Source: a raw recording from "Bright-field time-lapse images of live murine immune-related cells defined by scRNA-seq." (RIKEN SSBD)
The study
The depositors filmed single live mouse cells in bright field, then isolated each with an automated cell picker and profiled it by single-cell RNA sequencing, which gave its type. One set covers three cell lines (T cell, leukemia, hematopoietic progenitor), apparently imaged as a mixture (inferred from the file name); another covers primary blood CD4+ T, CD8+ T and B cells.

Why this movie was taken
It is one of many recordings in a collection pairing label-free images with sequencing-defined cell type. This cell was assigned to the T cell line. Nikon Ti2-E inverted microscope, 20x objective, one focal plane. Grey level is optical contrast and depends on focus; there is no reporter. 30 frames, 1 min apart, 0 to 29 min. The field is a 32 x 32 µm crop, enlarged 4x (0.08 µm per pixel as shown; original 0.32 µm), with fixed contrast and no frames dropped or averaged. The crop appears to be re-centred on the cell in each frame (inferred), so travel cannot be read and surrounding objects may shift for that reason. Any other cell in view is of unknown type. No treatment, stimulus or control is recorded; medium, temperature and substrate are unknown.

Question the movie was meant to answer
What do the shape, outline and internal texture of a live T-line cell look like over about half an hour, and do they change?

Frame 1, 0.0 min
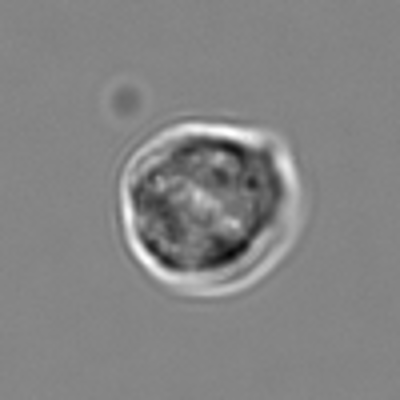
A T-line cell is a suspension lymphocyte: a large nucleus fills most of the cell, wrapped in thin cytoplasm with mitochondria, vesicles and lysosomes. A contractile actomyosin cortex under the membrane sets its shape. In other lymphocytes, local actin polymerisation pushes out ruffles and lamellae, while cortical tension rounds the cell up or drives blebs where membrane detaches from cortex. Without a reporter, this recording can show only the results, as changes in outline and texture over half an hour. Sequencing supplies the cell's identity, not the cause of any change.

At the start the cell is rounded but not at rest along its whole edge. Its granular body spans about 11 µm, or about 14 µm with the optical halo and pale margins, large enough to fit a growing, cycling line cell. The surface is angular at one shoulder, and a pale, organelle-poor margin separates the granular body from the outer edge along the flank next to it, with a smaller one on the far side. These margins are probably thin lamellae or broad, shallow blebs, though focus could exaggerate the doubled contour. The interior is coarsely textured, with a few compact dark spots that may be vesicles or lipid droplets; the nuclear border cannot be traced with confidence. The continuous, sharp outline and lack of swelling or fragmentation suggest an intact, probably living cell.

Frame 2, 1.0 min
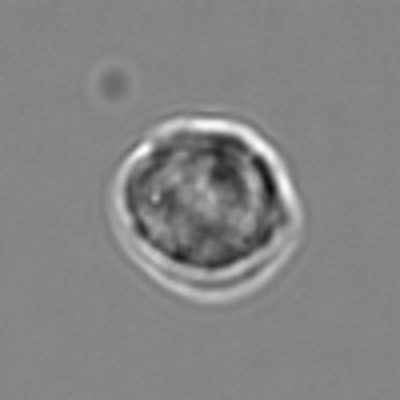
Within a minute the T-line cell has either reorganised its surface or rolled, probably with some of both. The pale, organelle-poor margin on one flank is now a longer, smoother crescent along the neighbouring side, the angular shoulder has softened, and a new blunt corner sits at one end of the crescent. Corner and margin seem displaced in the same direction by a similar angle, as expected if a loosely attached cell turned. But the compact dark spots do not reappear where a simple in-plane turn would put them, so tilting, organelle movement or refocusing must contribute.

If the margin itself is being remodelled, actin-driven spreading of a thin lamella or a shallow, broad bleb would fit; bright field cannot separate these. The smaller margin on the opposite side is no longer distinct, while a shallow notch interrupts the outline nearby. Overall size is nearly unchanged and the outline stays closed, so nothing indicates swelling or lysis.

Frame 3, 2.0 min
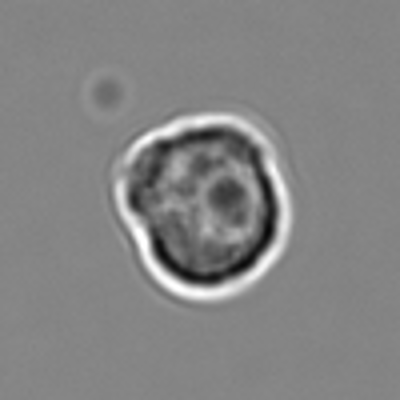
The T-line cell has lost its broad pale margin within a minute, so that margin was short-lived or has rolled out of profile. A single thick contour now follows the flank where the crescent lay. The overall outline is almost the same size, but the granular body has lengthened by about 1.5 µm across that axis, so cytoplasm filling the margin space fits better than simple withdrawal of a lamella or bleb; tilt could contribute. In other cells, blebs stop expanding and start rebuilding cortex within 10–30 s (PMC4632591), so such a change would fit between two frames. The edge is not simply rounding up: a blunt lobe bulges from one side, bounded by a clear concavity below it and a shallower one above, probably from uneven cortical tension or protrusion.

Inside, a compact dark body about 3 µm wide, with a smaller one beside it, now lies in a paler zone. It could be a nucleolus, prominent in many growing lymphoid lines, or a large vesicle; the nuclear envelope remains untraceable. The cell probably tilted or changed height, since the neighbouring particle's nearly unchanged appearance argues against a large stage refocus. The unbroken outline still suggests an intact cell.

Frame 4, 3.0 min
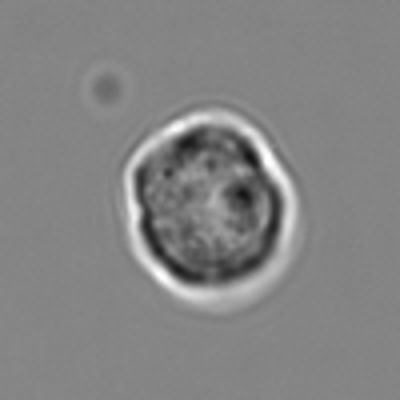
The T-line cell is reshaping its surface with little evidence of a large turn: the compact dark body stays near the same flank, so the outline changes now look more like real cortical remodelling than rolling. The blunt lobe has mostly been absorbed into a flatter side, and the concavity below it has shrunk to a small notch. The opposite shoulder has become more clearly indented. Actomyosin tension rising in one patch of cortex while relaxing in another would explain this, though a slight tilt could contribute.

A faint, soft-edged margin now extends beyond the dark contour at the end away from the lobe. It may be a new thin lamella or shallow bleb, or part of the cell lying out of focus. The cytoplasm looks more finely granular and the dark body has a smaller, darker core, probably because a different depth is in focus; whether it is a nucleolus or a vesicle remains open. The outline is still closed, without clear swelling.

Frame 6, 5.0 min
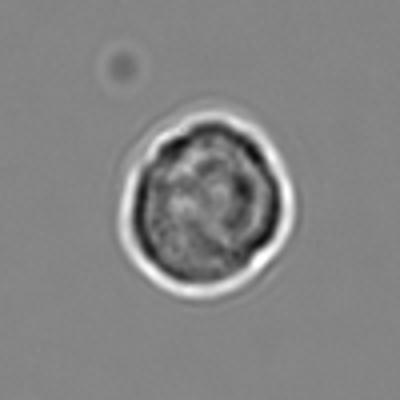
The T-line cell keeps producing short-lived surface margins, and each one appears at a new place. The soft margin of 3 min faded first. A thin, organelle-poor crescent then lifted off the neighbouring flank, split from the granular body by a sharp inner contour. A minute later that contour had gone, and granular cytoplasm reached a smooth outer edge at nearly the same distance. This fits a shallow bleb: membrane detaches, fluid fills the gap, then the old cortex disassembles and organelles flow in. A lamella or a tilt could look similar.

The next shoulder round now carries a stepped notch with a faint margin outside it, while the flank opposite has pinched in. Blebs that travel round the edge occur in other rounded cells, but three positions are too few to claim that here.

The compact dark body now appears as part of a curved band around a paler zone, making a single discrete vesicle less likely; condensed chromatin, a nucleolus or clustered organelles remain possible.

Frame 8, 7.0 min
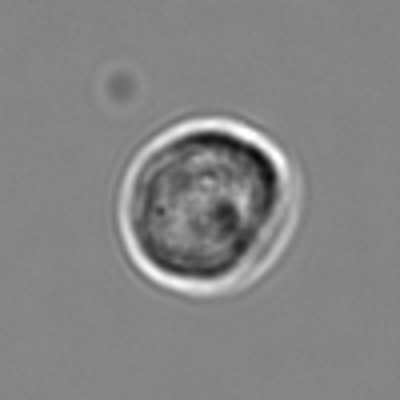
The T-line cell's pale margin now looks like a disturbance travelling round its edge. The notched shoulder of 5 min smoothed over as a faint crescent lifted from the next flank. By 7 min that flank had a thick, dark contour again and a clearer crescent lay farther round in the same direction. The two steps together cover roughly 150° of the circumference, while the compact dark body turned only about 45° the same way, so whole-cell rolling probably contributes but does not account for it all.

This strengthens the travelling-bleb reading I held back from at 5 min. In other rounded cells, membrane peels from the cortex at the leading side of such a bleb while new actomyosin cortex reforms behind. The nearly straight body edge under the crescent would fit old cortex still under tension. Because blebs elsewhere expand in 10–30 s and retract over 1–2 min (PMC4632591), one-minute frames cannot tell one moving bleb from new ones opening in turn; a travelling lamella also remains possible.

Overall size is nearly unchanged and the outline stays closed, so the cell appears to redistribute its volume without swelling.

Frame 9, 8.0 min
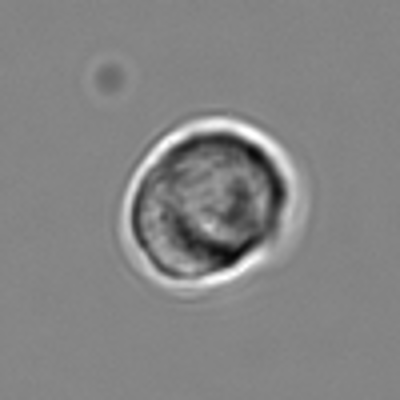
The T-line cell has drawn in the flank that carried the crescent, and its surface disturbance has probably passed to the next sector round, in the same direction as before. That flank is now flat to slightly concave with a bright, sharp border, as expected if re-formed actomyosin cortex pulled the membrane back; only a faint, soft margin remains at its trailing shoulder. Beyond it, a thin-rimmed, paler lobe is set off by a thick, curved dark band that runs into the retracted edge. The band may be a constriction fold or old cortex with organelles packed behind it, and the lobe a bleb beginning to fill with cytoplasm. But the outer edge there barely advanced, so a fold seen through a tilted cell could look the same.

A small dark spot near the far flank hardly moved, and the larger dark body, if it is the same one, shifted slightly the other way. That argues against simple in-plane rolling as the main cause and supports cortical remodelling. The outline remains closed.

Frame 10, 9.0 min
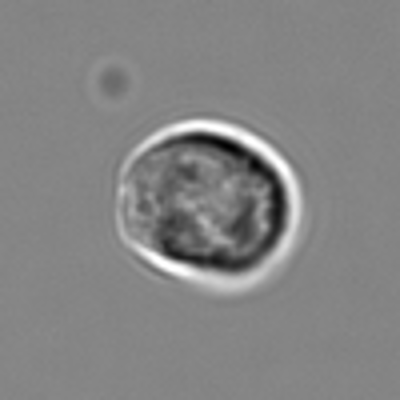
The T-line cell has passed its surface bulge to the next sector round, in the same direction as before. The flank that carried the thin-rimmed lobe at 8 min is now drawn in almost straight, and a blunt, pale lobe bulges just beyond it. The earlier dark band no longer crosses the cell: the thick contour ends abruptly near the lobe's base, with a fainter patch inside it, as if the boundary between contracted body and lobe had moved along. Behind it, the concave flank has filled out into a smooth, thick-edged curve.

The lobe contains fine granules and small dark spots, so cytoplasm already occupies it, which fits a filled bleb better than an organelle-free lamella. Its weak rim suggests a thinner or differently focused region. The larger dark body, if the same one, moved much less than the lobe, so rolling alone is unlikely, although tilt could contribute. Probably the cortex contracts behind the lobe while a weaker patch yields ahead, without clear swelling.

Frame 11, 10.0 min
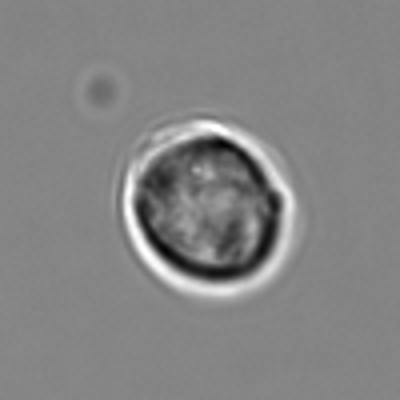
The T-line cell has pulled in its filled lobe, and the surface disturbance has again moved to the next sector in the same direction. A thick, smooth contour now covers the lobe's former flank, probably where actomyosin cortex has re-formed and contracted. Just beyond it, a thin, organelle-poor margin with a doubled outline stands off a flattened body edge. That fits a fresh, shallow bleb over older cortex, although a lamella or ruffle could look alike.

Rolling deserves more weight here than I gave it at 9 min: the interior texture and the larger dark body, if it is the same one, both turned roughly 20° in the same direction, while the disturbance moved about 40–50°. The lobe's change from granule-filled to clear still points to remodelling.

The opposite shoulder now has a small, sharp corner beside a straightened flank, perhaps a cortical fold. The cell is rounder and slightly smaller in projection, consistent with the lobe's contents returning to the body or with tilt.

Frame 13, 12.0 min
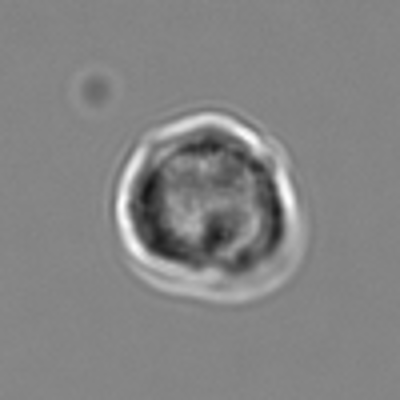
The T-line cell briefly rounded up, then pushed out its broadest organelle-poor margin so far, and the main site of activity kept advancing in the same direction. At 11 min a thick, almost circular contour had replaced the earlier margin and the sharp corner, with only a faint doubled edge about a quarter turn ahead of it. By 12 min a pale skirt, at its widest about 2 µm, wraps the end nearest the larger dark body, its centre another 70° or more farther round. The skirt adds roughly 1.5 µm to the projected width, while the granular body keeps about the same size. A large shallow bleb or a spreading lamella would fit, probably with tension failing or actin assembling over a long stretch of edge.

The dark body also turns in that direction, but by less than about 15° a minute, so in-plane rolling explains only a small part of the advance and the travelling-bleb reading gains support. It is no longer a single tidy disturbance, however: a notched shoulder and an opposite fold are disturbed at the same time, so several surface events may overlap.

Coarse, dark granules now ring a paler centre, possibly organelles around the nucleus, although tilt or a change in cell height could contribute. The outline remains closed.

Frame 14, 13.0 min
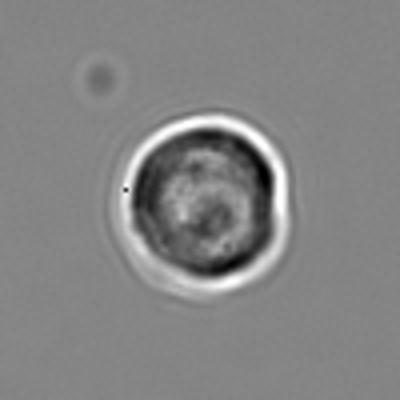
The T-line cell has pulled in most of its broad skirt and returned to a rounder form within a minute. The outer edge beside the larger dark body drew back by roughly 1.5 µm, while the granular body kept nearly the same width. Granules did not fill the skirt out to its former edge, so withdrawal fits better than the bleb filling I suggested for 5 min. Re-formed actomyosin cortex under a bleb, or collapse of a thin lamella, could do this.

The notched shoulder and opposite fold have smoothed into a thick, continuous contour, probably as cortical tension evened out and the cell became taller. The neighbouring particle's similar appearance argues against a large stage refocus. Rounding is incomplete: one side is slightly flattened, and a shallow pale margin remains beyond the skirt's widest part, again farther on in the direction of travel. The edge therefore probably recovers first behind the disturbance and last ahead of it.

The larger dark body, fainter now, moved only about 10–15° the same way, so a depth change is likelier than much in-plane rolling. The tiny black speck on the rim is probably a pixel artefact, not a granule.

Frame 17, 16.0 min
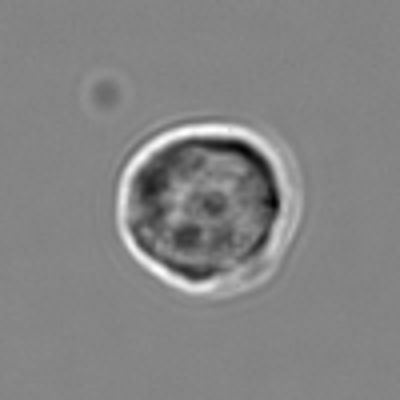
The T-line cell's surface activity has stopped advancing round the edge. From 14 to 16 min it stayed on one side, a little behind the last withdrawn margin, and one bulge there passed through several stages. At 14 min a faint, organelle-poor margin lay outside a straightened body edge. By 15 min granular cytoplasm occupied a blunt lobe, with a notch on one side and the thick contour ending abruptly at its base. This fits a bleb filling as old cortex gives way, reviving the sequence from 5 min for this bulge, unlike the skirt. By 16 min a dark body contour again crossed the base, with a pale margin about 1–1.5 µm wide outside it. Contracting cortex may have driven organelles back, or a new bleb or lamella formed; faint texture remains at one shoulder.

On the opposite flank, granules reach an edge that has lost its dark rim, perhaps a second weak patch of cortex. A second, competing site could be what broke the orderly travel, though that is a guess. Two compact bodies are now clear, making nucleoli somewhat more plausible, though a depth change or tilt probably contributes. The outline remains closed, without clear swelling.

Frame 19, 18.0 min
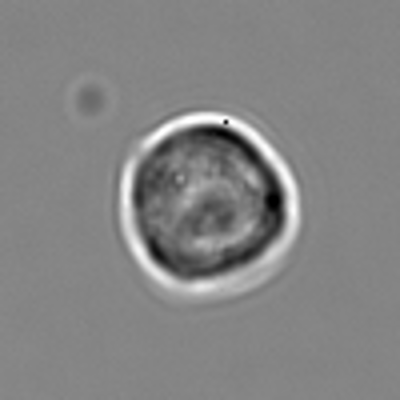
The T-line cell pushed out two organelle-poor margins on opposite flanks at once, then drew most of both back within the next minute. At 17 min the existing margin had widened, and a second crescent had opened on the flank where the dark rim was missing at 16 min, supporting a second weak patch of cortex. Each reached about 2 µm, lengthening the cell by roughly 2 µm while the granular body kept about the same width. Two blebs are a good fit, with notches perhaps marking where membrane was still held; paired lamellae cannot be excluded.

By 18 min a thick contour had returned around most of the edge and the body was broader across its former short axis, as expected if re-formed cortex contracted and fluid returned. A soft margin persists on one lower flank. A dark spot at the rim barely turned, so in-plane rolling cannot explain this, and simultaneous margins further weaken a single travelling bleb.

The two compact bodies have blurred into one broad patch, so their identity as nucleoli remains uncertain.

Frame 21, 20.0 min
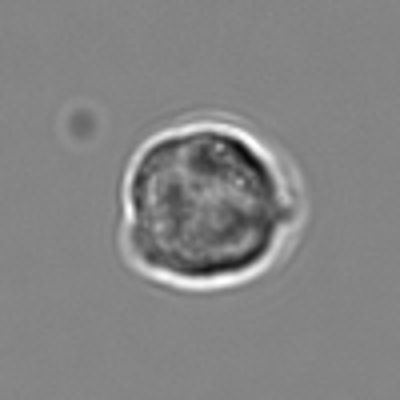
The T-line cell tightened almost all of its edge, then gave way at several places within a minute. At 19 min a thick contour enclosed nearly the whole body, which had narrowed by 1–2 µm across one axis, with only a faint margin at one lower shoulder. By 20 min that shoulder is a blunt lobe containing fine granules, with a weak rim and a notch above it, as expected if a shallow bleb filled with cytoplasm.

On the opposite flank, a new organelle-poor margin stands about 2 µm beyond the body, and a short, dark plug of cytoplasm crosses part of it. The cortex may have opened locally and let organelles squeeze into a bleb; a membrane fold or an attachment left between body and membrane could look alike. The plug lies near the dark rim spot of 18 min, but continuity is uncertain. A fainter, thin margin lines the upper edge.

These overlapping sites further weaken my single travelling bleb. The outer outline appears closed, without clear swelling.

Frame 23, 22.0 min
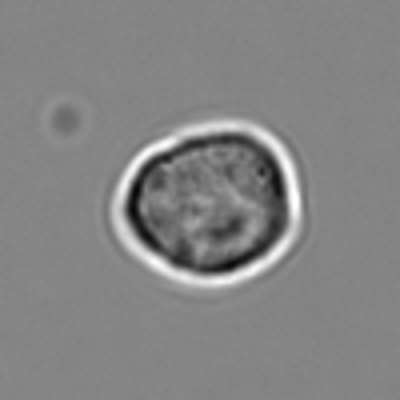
The T-line cell has closed its open surface sites one after another and, for now, holds a continuous edge, probably as actomyosin cortex re-formed beneath each one. By 21 min a thick contour had replaced the granule-filled shoulder lobe, and the opposite margin had shrunk to a thin crescent with the plug reduced to a stub. The upper flank gave way meanwhile, with fine granules and small bright spots reaching a weak rim; by 22 min that patch had closed too, leaving a shallow indentation. That flank lies beyond the shoulder lobe in the direction the disturbance took during the first quarter hour, so a short run of travel may have resumed.

The granular body lengthened by roughly 1 µm while the outer edge changed little, so cytoplasm probably filled much of the former margin space. The cell is blunt and angular rather than round, so tension may still be uneven.

The plug turned about 20° by 21 min, opposite to that travel, yet the interior patches shifted less. A compact dark spot now lies inside the rim nearby, possibly its withdrawn contents or an unrelated vesicle. Most patches have since faded, suggesting tilt or a height change. The outline is closed, without clear swelling.

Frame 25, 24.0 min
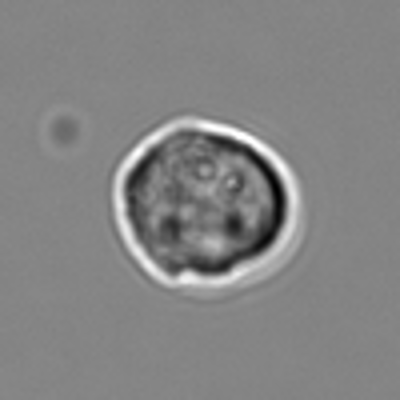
The T-line cell's evenly held edge lasted only briefly before parts of its cortex gave way again. By 23 min the short axis had widened by about 1 µm, and granules reached weaker rims on the lower end and one side. By 24 min that side and the upper end remain granule-filled with weak rims, while the opposite flank has a thick contour and a thin, organelle-poor margin beyond its lower part. A sharp notch separates these regions at the lower end, as expected where taut cortex meets a cytoplasm-filled bleb; a membrane fold is also possible.

The two compact dark bodies kept nearly the same positions and spacing, about 5 µm, from 23 to 24 min. This argues against a large in-plane turn and makes nucleoli more plausible, though not proven. Two ring-like bodies, about 1.5–2 µm across, are newly clear at 24 min. They are probably vesicles or vacuoles; fresh uptake by macropinocytosis is possible, but a change in height could have brought existing ones into focus.

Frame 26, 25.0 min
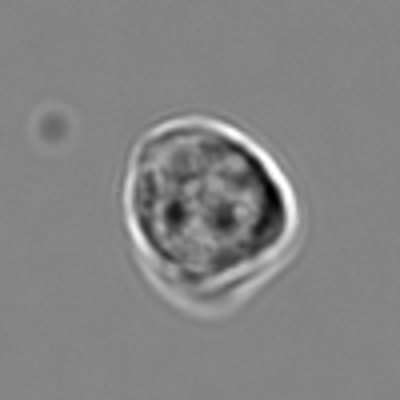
The T-line cell has thrown out a broad, organelle-poor margin over its lower end, where taut cortex met a granule-filled region at 24 min. The margin buries the notch and stands about 2 µm or more beyond the granular body, which tapers beneath it behind a nearly straight border on one side. A large shallow bleb lifting off old, tense cortex fits well; a lamella or ruffle could also produce the doubled edge. Faint granules and a small dark tip at the body's apex may be cytoplasm starting to enter the gap. The upper side flank keeps a weak rim, while the flank opposite remains thick-edged but flatter.

The two compact bodies persist but lie closer, about 4 µm apart instead of 5, as expected if the nucleus tilted or deformed while the body narrowed. Nucleoli remain plausible. Both ring-like bodies are no longer distinct, so a depth change now seems likelier than fresh macropinocytosis to explain their appearance. The outline remains closed.

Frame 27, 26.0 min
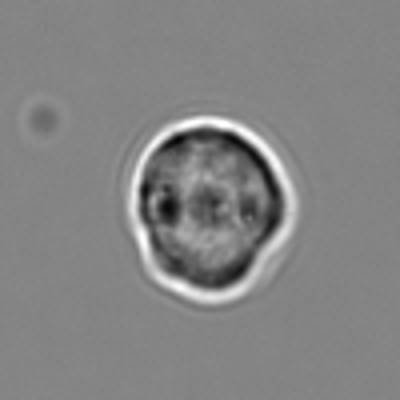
The T-line cell has resolved its broad lower margin within a minute, probably by partial filling plus withdrawal as actomyosin cortex re-formed under the membrane. The outer edge there drew back by roughly 1 µm, while the tapered granular end broadened into a blunt lobe with its own thick contour. This supports a bleb partly invaded by cytoplasm, although a collapsing lamella over a rounding body could look alike. A concavity on each side of the lobe may mark tauter cortex; a faint remnant of the margin still lies outside one of them.

The upper side flank, weak-rimmed at 25 min, also has a firmer dark border, so tension has probably recovered around most of the edge, or the cell has become taller.

The left compact body persists almost in place, arguing against a large in-plane turn. Its partner is now a diffuse central patch, with another dark patch farther across; either could be the former second body, so matching them as two nucleoli is less secure.

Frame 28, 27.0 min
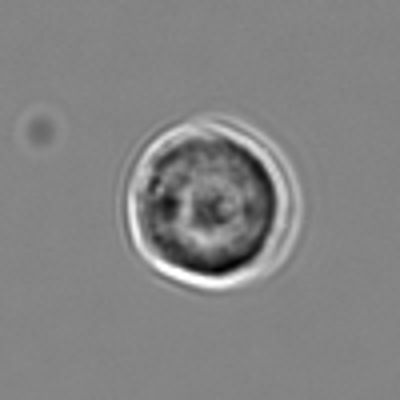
The T-line cell has pulled its blunt lower lobe back into the body and lifted membrane elsewhere, probably because contracting actomyosin cortex pushed fluid toward weaker sites. The granular body is now almost circular, about 2 µm shorter along its former long axis and 1 µm narrower, and both concavities beside the lobe have gone. A thin, organelle-poor crescent runs from the upper end down the whole side flank, outside a thick, smooth contour. This fits membrane detached over taut old cortex, though a lamella could look alike. A second pale gap has opened on the opposite upper flank, where the dark rim is broken beside a small granule cluster, so the surface is again active at two sites.

The left, central and right dark patches nearly kept their places, so in-plane rolling is unlikely. The body's smaller projection probably reflects fluid in the margins plus a taller shape. The outline remains closed.

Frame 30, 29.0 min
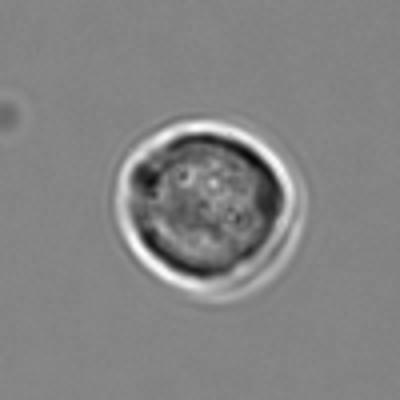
The T-line cell let cytoplasm into the upper part of its crescent, then closed that site while a clear margin persisted farther down the same flank. At 28 min fine-textured cytoplasm filled a weak-rimmed lobe there, with a sharp notch above and a broken dark band at its base, as expected if old cortex gave way beneath a bleb. By 29 min a thick contour covers that flank, probably re-formed actomyosin cortex, and an organelle-poor crescent stands off a flattened body edge lower down. The granular body is about 1 µm wider.

The left dark body, if the same one, now lies almost at the rim, where the contour is interrupted. A nucleolus therefore looks less likely than an organelle cluster, correcting my earlier leaning. It turned roughly 25°, so some rolling contributes, and new fine rings inside suggest a depth change.

Over half an hour, the cell repeatedly remodelled its edge without clear net swelling or a lasting front; its most orderly behaviour was the one-way travel of the disturbance during roughly the first 13 min. Blebbing under uneven cortical tension explains the filling and closing best, but it is not secure. Primary T cells are thought to rely on lamellipodia or filopodia, and in one study cytotoxic T cells blebbed only after loss of the actin nucleator subunit Arp3 (PMC7028084). Thin lamellae therefore remain a real alternative, and the trigger is unknown.

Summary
This T-line cell probably shapes its surface by balancing actomyosin tension and internal pressure against membrane–cortex attachment. Where cortex weakens or membrane detaches, fluid can lift the edge as a bleb; re-formed cortex can then pull it back. No molecule was labelled, so this mechanism is inferred, and thin lamellae could produce part of the same picture. Primary T cells usually use lamellipodia, and in one study cytotoxic T cells blebbed only after Arp3 loss (PMC7028084).

The cell began rounded with pale margins (0 min). Until about 13 min the disturbed part of its edge moved round the cell almost always in one direction, by roughly 90° a minute on average, completing two to three turns; its position is ambiguous at 3 and 6–7 min. A dark internal body stayed put from 2 to 5 min, then turned the same way at only about 15° a minute, so rolling explains a small share. After near-rounding at 11 min, a broad skirt appeared on the next sector (12 min) and mostly withdrew (13 min). The travel then stalled (14–16 min). Later activity was less orderly: one bulge filled with granules (15 min), opposite margins opened together (17 min) and several sites were active at 20 min. The edge closed by 22 min, then weakened again. A broad margin at 25 min partly filled and withdrew by 26 min, and a crescent remained at 29 min. The outline stayed closed, with no clear net swelling or lasting polarity.

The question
The cell is rounded to blunt and angular. Its granular body is about 11–12 µm across, and the whole outline with its halo averages 14–15 µm. A thick contour bounds the body, often with an organelle-poor crescent outside. Its shape and outline clearly change, often within a minute, yet it ends close to its starting size (compare 0, 7, 13, 22 and 29 min). Internal texture also changes, from coarse granules to diffuse patches or fine rings, but tilt, height and focus contribute, and the nucleus cannot be traced.

The movie therefore answers the question clearly for outline and only partly for texture. One cell cannot show what is typical or specific to T-line cells.

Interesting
1. Margins had different fates: the 12 min skirt mostly withdrew without filling, whereas the body filled out to the old edge after the margins of 1 and 4 min, and granules entered the bulge at 15 min. Perhaps old cortex sometimes persists and sometimes breaks down beneath a bleb. Blebs in other cells expand in 10–30 s and retract over 1–2 min (PMC4632591), so one-minute frames miss most of each cycle. Confidence is moderate for the pattern, low for the mechanism. Fast imaging of labelled membrane, actin and myosin, with myosin inhibition, would test it.

2. Surface activity circled the edge in one direction until about 13 min, then stalled and appeared at several sites (17 and 20 min). The order is far stronger than shuffled frames would give, and three other T-line cells and one leukemia cell filmed the same way showed no comparable run. Coupling between neighbouring patches of cortex may switch between travelling and scattered activity. Confidence is fairly high that the early order is real, moderate for its direction because steps near 90° are coarsely sampled, and low for the cause. Volumetric imaging at a few seconds per frame, with a surface fiducial, would test it.

3. The cell and the neighbouring particle moved apart, from roughly 11 to 18 µm between centres, mostly after 24 min. Re-centring cannot change this separation. Relative movement is fairly certain, but bleb-driven migration is only one possibility; particle drift, diffusion or flow is equally plausible. Uncropped tracking against fixed substrate marks, with and without confinement, would test it.

